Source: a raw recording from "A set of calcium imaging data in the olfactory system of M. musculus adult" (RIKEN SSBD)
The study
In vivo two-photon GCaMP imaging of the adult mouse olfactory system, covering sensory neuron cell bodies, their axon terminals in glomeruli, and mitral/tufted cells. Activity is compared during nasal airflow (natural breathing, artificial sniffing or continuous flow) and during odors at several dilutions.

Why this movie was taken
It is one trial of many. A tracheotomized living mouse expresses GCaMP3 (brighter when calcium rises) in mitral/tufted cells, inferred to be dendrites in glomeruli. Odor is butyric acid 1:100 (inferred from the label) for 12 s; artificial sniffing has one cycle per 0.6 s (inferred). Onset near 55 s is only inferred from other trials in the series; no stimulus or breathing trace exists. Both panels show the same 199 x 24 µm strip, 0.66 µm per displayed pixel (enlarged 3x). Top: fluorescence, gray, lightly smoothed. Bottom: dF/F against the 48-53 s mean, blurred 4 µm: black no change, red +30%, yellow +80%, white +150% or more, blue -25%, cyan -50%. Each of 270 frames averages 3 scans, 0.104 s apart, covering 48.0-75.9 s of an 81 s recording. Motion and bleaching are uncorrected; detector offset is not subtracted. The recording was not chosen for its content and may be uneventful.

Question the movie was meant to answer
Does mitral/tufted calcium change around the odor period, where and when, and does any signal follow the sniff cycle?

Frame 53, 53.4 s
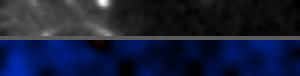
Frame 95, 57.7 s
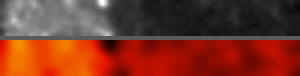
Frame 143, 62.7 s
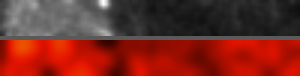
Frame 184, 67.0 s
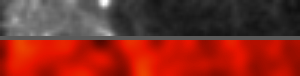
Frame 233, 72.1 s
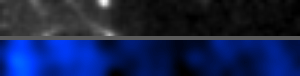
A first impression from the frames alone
The neighbouring tissue's odor response is shifted late at both ends, not just weaker. Seen: at 55.9 s the neuropil is strongly raised while the tissue is only slightly raised; by 56.7 s the tissue is comparably bright. At the end the neuropil crosses baseline by 67.3 s, but the tissue makes one more hump near 67.6 s. Inference: a weak input crossing a threshold late should start late but would be expected to stop early. A shift at both ends better fits delayed odor arrival at other sensory neurons, slower synaptic circuitry, or persistent activity. Early silencing of the neuropil could make the tissue's end only appear late.

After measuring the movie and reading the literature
Tissue beside a glomerulus responds late to odor
When a mouse smelled butyric acid, one bright region of its olfactory bulb switched on and off within about one sniff, while dimmer tissue tens of micrometres away took about two sniffs to reach full response and about four to fade, in 4 of 4 repeat trials of one field; the cause is untested.

The tests that would settle the cause cannot be run here: no odor trace, sensory-axon recording, other dilution or odor-free trial was available. One test also went against my first reading: a slow filter does not beat a fixed delay everywhere.

What is seen: a bright neuropil, probably part of one glomerulus, lies beside dim tissue. Both follow the artificial sniff before odor, in phase to within about 15 ms. In 4 of 4 trials of this one field the tissue then lags at both edges: half-rise by 0.52-0.67 s and half-fall by 0.61-1.26 s (other trials opened). Two halves of the neuropil show no lag by the same measure. The tissue starts in the first odor sniff at a third to under half of plateau and is nearly full by the second. After odor, while the neuropil drops below baseline, the tissue averages 0.78-0.93 of its late plateau for a cycle (single trials 0.61-1.16, depending on binning), then about 0.4, and fades over about four sniffs.

The first reader's stills overstate the onset gap, because the tissue is near a sniff trough at 55.9 s, and the regions part in sniff phase during odor, mostly because the neuropil moves earlier. The extra hump is the first of a decaying series.

Scattered light cannot make the late end: the signs are opposite, and subtracting it lengthens the lags. It may make up much of the first-sniff signal and part of the increase in lag with distance. A threshold alone predicts an early stop. Suppression of the neuropil probably widens the offset gap. Averaging and blur are too small to produce lags of half a second.

The tissue therefore probably has its own late odor signal (about 80%). Why is open. Near the neuropil a filter fits better than a delay in 4/4 trials with either drive; at the far end a delay is as good or better. Late odor arrival, slow circuitry and persistent activity remain possible, as do weaker glomeruli, lateral or out-of-focus dendrites as the source. The interpretation that a shift at both ends argues against a simple threshold is supported; its mechanisms are not distinguished.

This is of a known kind. Moran et al. (PMC8059884) describe fast, slowly rising and slowly ending responses in different glomeruli to one odor. The probable source paper could not be read. What is left as new is a repeatable, measured side-by-side example in one field.

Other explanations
1. LATE ARRIVAL AND LATE DEPARTURE OF ODOR at other receptor zones in the nose. For: a fixed delay of 0.66-0.80 s fits the far tissue as well as or better than a filter. Against: near tissue fits a filter better in 4/4 with either drive, and the tissue starts in the first odor cycle. Untested; about 35%, as one version of the kept explanation.

2. SLOW SYNAPTIC CIRCUIT OR PERSISTENT ACTIVITY. For: filter fits to near tissue, gradual decline. Untested; about 35%, as the other version.

3. NEUROPIL SUPPRESSION MAKES THE TISSUE ONLY APPEAR LATE AT OFFSET. For: the neuropil falls to about -0.2 and loses its sniff rhythm. Against as the sole cause: the tissue holds 0.61-1.16 of its own plateau in the next cycle, and the onset lag needs another cause. About 30% as a substantial contributor to the offset lag.

4. SCATTERED OR BLURRED NEUROPIL LIGHT. For: first-cycle tissue change is 8-11% of the neuropil's in raw units and falls with distance, so bleed may supply much of it and part of the lag gradient. Against: after odor the signs are opposite, and subtraction lengthens both lags. Under 5% as the main cause.

5. SLOW SENSOR OR CALCIUM CLEARANCE in the tissue. For: filter fits. Against: the same GCaMP3 falls with tau 0.17-0.28 s in the neuropil, though suppression may speed that. About 15% (inference).

6. THRESHOLD ON A WEAK INPUT. Predicts an early stop; contradicted as a sole account in 4/4. About 5%.

7. MOTION OR FOCUS. Lateral epoch shifts differ between trials while the effect repeats; the steadiest movie (other4, x SD 0.15 µm) shows it too. Depth was not measured. Under 3%.

Percentages overlap, because several can act together.

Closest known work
NEAREST: PMC8059884 (Moran et al. 2021; opened). Same: glomeruli responding to one odor include immediate transients, slow "facilitating" rises and "prolonged increases that returned slowly to baseline after odorant offset"; higher concentration recruits slowly increasing responses in weakly responsive glomeruli; calcium follows glutamate input. Different: mainly glutamate sensors and identified glomeruli, 2-4 s odors, no paired onset and offset lag in the passages read. Left as new: only the measured side-by-side lags for one field, beside a region silenced after odor.

PMC3610170 (opened). Same: mitral/tufted GCaMP, respiration-modulated "non-responding" areas, diffuse responses attributed to lateral dendrites. Different: diffuse signal not significant with two-photon imaging; no late time course in the passages read.

PMC3578271 (opened). Same: OFF and inhibited responses near glomeruli. Different: juxtaglomerular cells; this tissue is active throughout the odor.

PMC7073388 (opened). Homologous glomeruli have similar onset, rise and decay times; not unlike neighbours.

PMC8127944 (opened). Plume tracking; onset and offset excluded.

PMC6397951 (abstract only): glomerulus-specific onset latencies in juxtaglomerular cells.

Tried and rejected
- Pure bleed-through: worst fit (squared error 0.54-0.70) and opposite sign after odor. Subtracting bleed lengthens the lags.
- Slow filter as clearly better than fixed delay: my earlier claim, withdrawn as a general statement; it holds near the neuropil but not at the far end.
- "Two to three sniffs to build up": narrowed to about two, since aligning bins to the tissue's sniff phase raises the second cycle to 0.91-0.95 of plateau.
- The tissue starting a full sniff late: rejected.
- The tail as only baseline sniff rhythm: rejected, because the cycle mean stays raised.
- Lateral motion: shifts small and inconsistent.
- Processing: averaging three scans limits timing to about 0.1 s; the 4 µm blur is small beside the 26 µm or more from the neuropil region to column 150 in the tissue; the 0.6 s running mean gives zero lag between neuropil halves. The unsubtracted detector offset scales the amplitude without shifting times. The excerpt covers both edges, but ends before the neuropil fully recovers.
- Concentration test proposed by the first reader: not possible, all available movies are 1:100.

